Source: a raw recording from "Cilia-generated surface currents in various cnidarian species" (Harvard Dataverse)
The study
The authors filmed live cnidarians of many groups (corals, anemones, corallimorpharians, zoanthids, octocorals, hydrozoans, scyphozoans, cubozoans and a staurozoan) after applying fluorescent beads, to trace any water movement along the body surface and study surface currents made by cilia. There are usually three specimens or colonies per species; no treatments or controls are recorded.

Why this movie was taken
It is one recording of that survey, not chosen for what it shows: live Anthopleura elegantissima, a solitary polyp with tentacles around an oral disc, specimen #2 of three. A concentrated suspension of 63-75 µm beads was applied at an unrecorded time. Single magnified colour view under red fluorescence lighting; beads are bright dots, clumps or out-of-focus discs, and glow enlarges them. Cilia are not labelled and no tissue stain is recorded. Orientation and µm/pixel are unknown; the round black border is the edge of the optics. Excerpt from 12.0 to 61.9 s of a 231 s video, chosen for a steady view, one frame in 5 kept (0.1668 s apart), assuming 29.97 frames/s is real time. Sinking, leftover flow, animal movement, mucus, or camera and focus changes can also affect how beads appear to move.

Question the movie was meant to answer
Do beads move along the animal's surface, and if so where, in which direction and how steadily?

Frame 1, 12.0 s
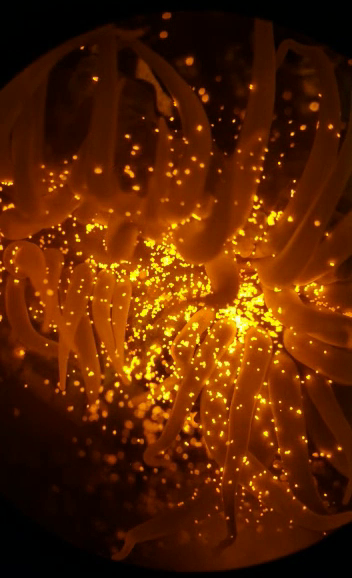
This is a living anemone polyp. Its hollow tentacles ring an oral disc with the mouth at its centre, and fluid pressure in the gut cavity, worked against by muscle, holds them out. In sea anemones generally, the outer epithelium carries cilia among mucus-secreting gland cells and stinging cells. The beating cilia can move a thin layer of water and mucus, clearing debris off the disc and tentacles or, in some species, helping carry food to the mouth. Neither cilia nor mucus is labelled here, so the beads serve as passive tracers: steady, directed travel along still tissue would point to ciliary transport, whereas sinking, leftover flow or tentacle bending would move them differently.

The polyp is now expanded, with long, tapering tentacles, some arching and some draped outward, so the animal is not retracted after bead application. The disc and tentacle bases hold crowded beads and clumps, while the tentacle shafts carry mostly scattered single beads or small groups. Blurred beads beyond the tissue lie at other depths, some probably still suspended. The crowding could reflect settling into the concave disc, trapping in mucus or earlier transport inward; one frame cannot separate these or show a direction, and the mouth itself is not clearly visible.

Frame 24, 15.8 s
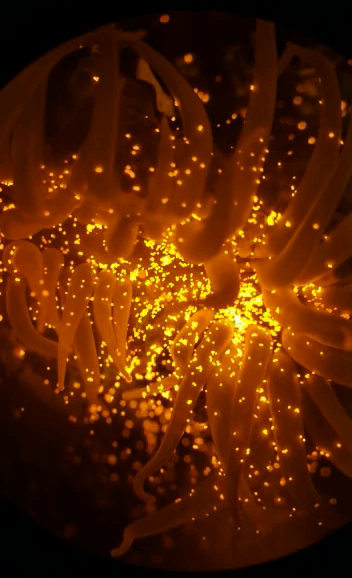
Tentacle muscle, rather than a surface current, accounts for the clearest movement on the animal in this interval. One tentacle, probably the bead-laden one passing behind the long central tentacle of the lower group, lifts and re-bends its free end from about 14 s. Between 15.2 and 15.8 s it pulls that end in rapidly. Its beads bunch toward its base as it shortens, and a smoother, sparsely beaded surface then lies beside the central tentacle, so the same tentacle has probably also rolled and hidden its beaded side; rapid ciliary clearing is less likely. A neighbouring tentacle slowly extends its hooked tip, while a slender one emerges at the disc edge.

In anemones generally, longitudinal muscle contracting along one side bends a tentacle, with gut-cavity fluid providing the resistance. The localized movement suggests individual control, though its trigger is unknown.

Beads on the disc and quieter tentacles mostly hold their pattern, so no sustained surface transport is evident over these four seconds. Many loose beads beyond the tissue do travel, mostly away from the disc on opposite sides of the crown, the fastest at about two to three apparent bead widths per second. Leftover flow from adding the beads, sinking, or water stirred by the animal could each contribute; nothing here singles out cilia.

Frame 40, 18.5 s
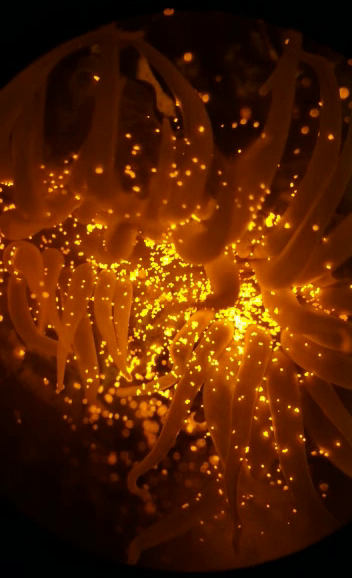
A tall tentacle on the far side of the disc shortens and leans toward its neighbour, most likely through contraction of its longitudinal muscle. It is nearly still until about 17.2 s, begins to move by 17.7 s and then pulls back quickly through 18.5 s, lowering its tip and uncovering the bent tip of the tentacle beside it. Beads along its flank travel toward the disc as a group, keeping much of their arrangement, and those farther out move more than those near the base. That graded displacement fits beads riding on shortening tissue; ciliary transport should instead carry them across the tissue, with no need for the tentacle to move. In anemones generally, such rapid shortening is under neuromuscular control, but its trigger here is unknown.

In the lower group, the outermost tentacle draws its hooked end inward and fades, probably also leaving the focal plane. Dense beads on the disc and those on quieter tentacles largely hold position, so no steady surface current is evident, although slow creep cannot be excluded.

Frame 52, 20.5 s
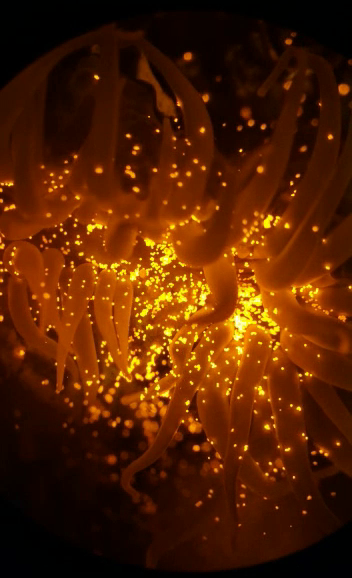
Several tentacles now move independently, with the quickest change in the one arching over the oral disc. Its free end stays tucked against the disc until about 20.2 s, then by 20.5 s swings across toward the bases of the opposite tentacles. One-sided contraction of its longitudinal muscle probably drives this. Anemones generally bend tentacles inward during feeding, but no capture or bead delivery to a mouth is visible, so this could equally be spontaneous flexing. Disc beads disappear beneath the tentacle where it arrives and reappear where it had lain, which is covering rather than clearing.

The tall far-side tentacle that had just contracted draws back a second time, mainly between 19.7 and 20.2 s. Its tip drops below its neighbour's bent end, and its flank beads pack closer to the disc margin with it. The hooked tentacle slowly swings outward and the outermost lower one continues to fade from view.

The uncovered disc beads and those on quieter tentacles largely keep their arrangement through these two seconds. Either ciliary transport is very slow here or mucus and clumping hold these large beads in place; the movie cannot tell which.

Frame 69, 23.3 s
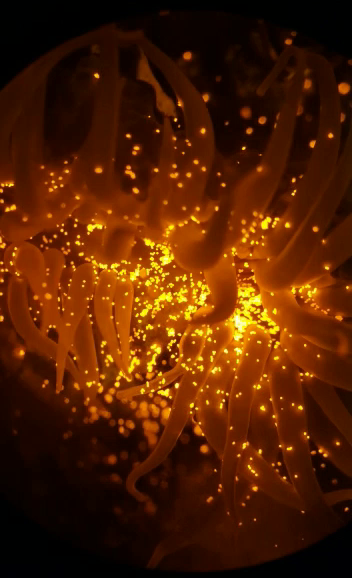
The tentacle that had pulled in sharply at about 15 s is now unfolding again, and there is still no sign of a disc-wide surface current. Passing behind the lower group, it uncurls its free end outward past its neighbours and, between about 21.5 and 22.0 s, swings or rolls to show a short row of beads along its flank. Nearer its base, beads return along the surface that had looked smooth and move outward together from about 22 s. Those near the base move little and those farther out move more, so they are probably riding on re-extending tissue, perhaps held by mucus, rather than being carried along it by cilia. Circular muscle squeezing the fluid inside could drive such a re-extension once the longitudinal muscle relaxes; ring and longitudinal muscles are both present in the tentacles of another anemone, Nematostella (PMC4088927).

A slender tentacle at the disc edge gradually emerges and sharpens, its beads staying with it, which suggests that it lifts toward the focal plane. The long central tentacle draws its tip back a little, and the tentacle arching over the disc retracts its tip slightly, probably through modest longitudinal muscle contraction.

Exposed disc beads still largely keep their pattern, extending the evidence against fast ciliary transport of beads this size. Slow creep, or flow that fails to move these trapped or clumped beads, remains possible.

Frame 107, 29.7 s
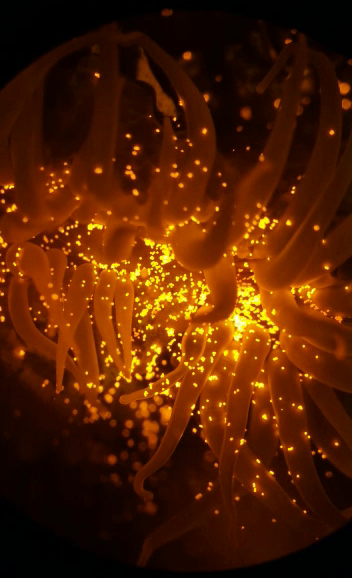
The polyp is in a quieter phase, and the main movement is the slow recovery of the tentacle that crosses behind the lower group. It keeps extending away from the disc and rolling slightly, so its bead-laden side again lies beside the long central tentacle. Beads over its surface move outward together: those near its base shift about one to three apparent bead widths, those farther out six or more. All are fastest before about 25.5 s and nearly stop by 28 to 29 s. This stretching pattern, and the halt when the tentacle halts, fit riding on extending tissue better than steady ciliary transport, although slip beneath a mucus layer cannot be excluded.

The hooked tentacle draws its bend inward slightly and curls its tip more by 28.7 s, probably through local longitudinal muscle contraction. The outermost lower tentacle becomes clearer again, so its earlier fading was probably a change in position or depth rather than lasting withdrawal.

Disc beads keep their pattern for over six seconds, strengthening the case against fast transport of these large beads. Loose beads beyond the tissue still drift, but more slowly than at the start, as leftover flow dying away would produce; settling could add to this.

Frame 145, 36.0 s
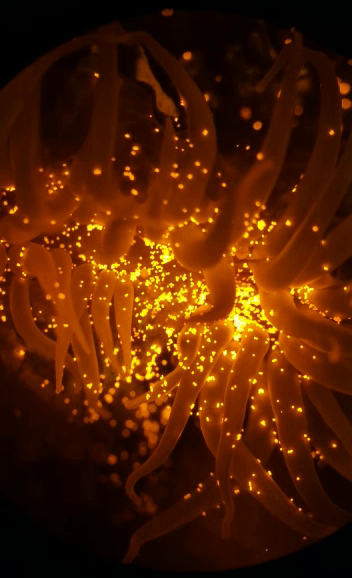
The polyp continues its slow postural adjustment, with tentacles extending, drawing back and bending separately, probably as muscle acts against the fluid inside them. The outermost lower tentacle moves outward and becomes clearer. Its paired and single beads travel with it and keep their spacing, as expected if they ride on the tissue. The hooked tentacle also swings outward and opens its bend, while the slender tentacle at the disc edge draws its tip back and blurs after about 33.9 s. Across the disc, a tentacle gradually angles its tip over a neighbour. The distal part of the long central tentacle grows more distinct, probably as it rises toward focus; this need not mean that it has lengthened.

The disc beads again keep their pattern, and the bead row on the crossing tentacle barely shifts now that this tentacle is nearly still. A steady current strong enough to move these beads would have displaced them without help from the tentacle, so little net transport is acting there. Slow creep or mucus adhesion remains possible.

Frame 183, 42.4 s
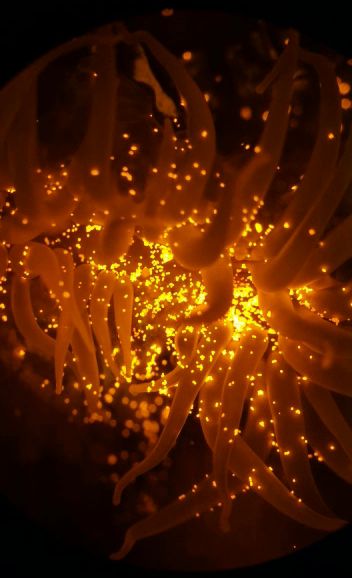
The slender tentacle at the disc edge makes the clearest movement, a brief muscular flex amid otherwise slow postural change. It shifts little until about 39.2 s. By 40.2 s it has swung its outer part up across the gap toward the tips of the neighbouring hanging tentacles, and by 42.4 s it has drawn back and partly lowered. Uneven contraction of its longitudinal muscle probably drives this, with no visible trigger. Its beads swing and return with it instead of washing off, so they probably adhere to the surface, perhaps through mucus.

The hooked tentacle keeps straightening, its tip moving outward and losing most of its curl. The outermost lower tentacle also slides farther out, carrying its beads along, probably by extending or shifting at its base.

Disc beads and those on quiet tentacles again hold their pattern, so the flex sets up no visible bead flow across the disc. A blurred bead beyond the far tentacles drifts slightly, as suspended material would in weak water movement.

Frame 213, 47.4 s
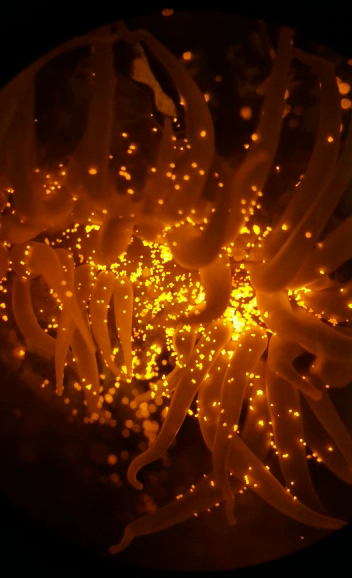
A tentacle beside the lower group makes the fastest movement here, a muscular sweep that starts only after 46.5 s. Within about half a second it bends sharply, opening a gap beside its upper neighbour, and by 47.4 s its free part lies across the neighbouring tentacle bases. One-sided longitudinal contraction probably drives it, with no visible trigger. Two beads on its own surface shift toward its base and turn out of view as it bends and rolls, and beads on some surfaces behind it are covered; neither is clearing by cilia.

The hooked tentacle reverses its earlier straightening: its tip pulls back and curls again, mostly between 43.2 and 45.7 s, then nearly stops. The slender tentacle at the disc edge continues to lower and draw back, its tip blurring while its beads shift with it. On the far side, the tall tentacle that contracted early in the movie is slowly extending again, carrying its flank beads outward, and the bent tip beside it becomes hidden.

Disc beads and those on quieter tentacles keep their pattern through this flexing, so there is still no sign of steady surface transport of these large beads.

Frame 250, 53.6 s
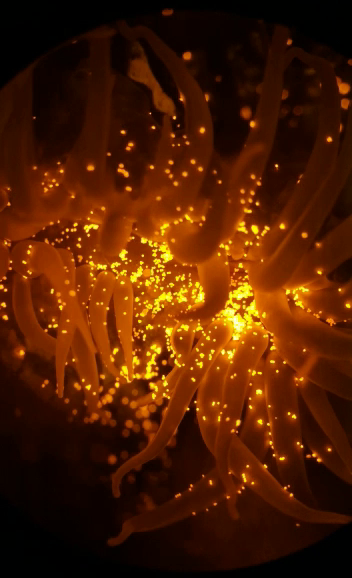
The tentacle that swept beside the lower group now swings back, so its sweep was a brief, reversible flex. Its free end straightens outward from 47.4 s, passing out of view by about 48.5 s, and the gap it had opened closes by about 50 s, leaving it against its upper neighbour again. Its bending muscle probably relaxes while fluid pressure or muscle on the opposite side straightens it. The bent tip of another tentacle, already present before the sweep, still overlies it and slowly lengthens. Beads along the neighbouring tentacle bases come back into view as the tentacle leaves, supporting the earlier reading that they had been covered rather than cleared by cilia.

The hooked tentacle reverses again. It changes little until about 48.4 s, then swings its outer half away from the group and opens its curl, still slowly by 53.6 s, as if muscle on the inner side of the bend relaxes. The tall far-side tentacle keeps extending, and the beads on its flank move outward with it.

Beads near the hooked tentacle's base barely move, and those on the disc keep their pattern. Steady surface transport of these large beads therefore remains undetected, although slower creep is possible.

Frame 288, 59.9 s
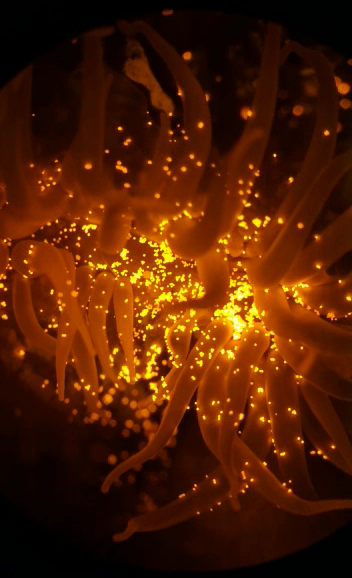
The polyp continues to alter its posture, and the far side of its crown, beyond the oral disc, now leans or extends slightly outward. Beads on several tentacles there creep away from the disc while keeping their spacing. Clumps at that disc margin shift less, and those deeper in the disc barely move. Such a graded shift fits beads riding on moving tissue, probably through muscle working against the fluid-filled cavity, more simply than a ciliary current.

The broad tentacle on that side makes the clearest late change: between about 58.9 and 59.9 s its outer part bends away from its neighbour, opening a gap, probably by one-sided longitudinal muscle contraction. The hooked tentacle straightens further, losing most of its tip curl by 57.7 s, while the outermost lower tentacle draws its tip back slightly.

Most disc beads keep their arrangement, so steady surface transport of these large beads remains undetected. Slow creep beneath these tissue shifts cannot be excluded.

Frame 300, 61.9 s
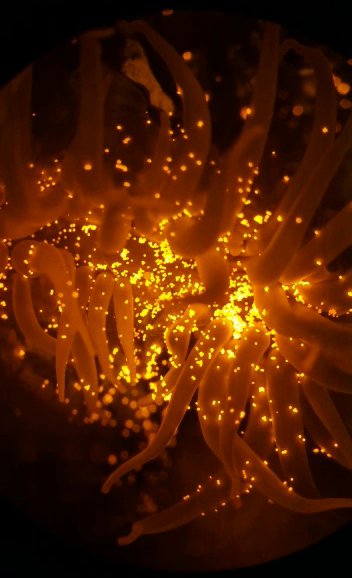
The polyp ends the excerpt still making small, separate tentacle movements while its beads stay largely in place. The broad far-side tentacle reverses the bend seen just before: its outer part swings back toward its neighbour and narrows the gap, with gradual movement over the two seconds. This probably reflects relaxation of the muscle that bent it, contraction on the opposite side, or both, working against the fluid inside. The outermost lower tentacle continues to draw its tip back slightly, and its beads shift with it.

Beads at the far disc margin and on the neighbouring tentacles keep their spacing as this tentacle passes, and the clumps deeper in the disc hold their pattern. Across these 50 seconds, most clear bead movement on the animal can be explained by tissue motion or covering. The movie shows no steady surface transport of these large beads, but that does not show the cilia are idle: weak flow, slow creep or mucus adhesion remain possible.

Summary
An expanded sea anemone holds out its hollow tentacles with fluid pressure, and muscle in the tentacle walls bends or shortens them. In anemones generally, ciliated epithelium and mucus can also carry particles over the surface, but neither is labelled here. The polyp stayed open for all 50 seconds, and its clearest activity was separate tentacle flexing. One tentacle in the lower group pulled in by 15.8 s, then unfolded slowly until about 29 s. A tall far-side tentacle shortened at 17.7–18.5 s and again by 20.2 s, then gradually re-extended, mostly after 36 s. The tentacle arching over the disc swung across it by 20.5 s. A slender tentacle at the disc edge flexed and returned at 39–42 s. Another swept over its neighbours at 46.5–47.4 s and had swung back out by about 50 s. The hooked tentacle repeatedly curled and opened, and a far-side tentacle bent and swung back at 59–62 s. Beads mostly rode with the tissue, while those on the disc largely kept their pattern.

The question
The movie answers this partly. Beads on the animal do move, but mostly with the tentacles beneath them: toward the disc as the tall tentacle shortened (17.7–18.5 s) and back out as it re-extended; outward, then stopping, with the unfolding lower tentacle (about 22–29 s); out and back during the slender tentacle's flex (39–42 s); and outward with the far-side tissue (53.6–59.9 s). These movements are intermittent and differ between tentacles. Disc beads that stay exposed throughout shift by a median of only about a tenth of their apparent width, with no shared direction. This argues against fast transport of these large beads, but slow creep, a weaker current or mucus adhesion remains possible. Loose beads beyond the tissue do drift, mostly away from the disc, the fastest at two to three apparent bead widths per second at first and much more slowly after about 30 s. Leftover flow dying away would fit; sinking or water moved by the animal could contribute.

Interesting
First, beads stay on tentacles through quick swings, as at 39–42 s, and through shortening and re-extension of the tall tentacle. Mucus, or adhesive threads discharged from spirocysts, may hold them. I am fairly confident of the retention, but not of its cause. Staining mucus and discharged threads, and comparing smaller or differently coated beads, would test this.

Second, beads crowd the disc and tentacle bases but are sparser on many shafts. This could reflect settling, trapping or inward transport before the excerpt. The pattern is clear, its origin unknown. Filming from bead application, with the polyp upright and tilted and with cilia reversibly arrested, would separate these.

Third, tentacles flex and reverse separately, without general retraction or visible delivery of beads to the mouth. This suggests local neuromuscular control and perhaps that inert beads are weak feeding cues; in another anemone, stinging cells are tuned to limit responses to non-prey signals such as water turbulence (PMC7250568). I am confident of the separate movement, but unsure about the response to beads. Tracking tentacles before and after adding plain beads, food-coated beads or seawater alone would test it.

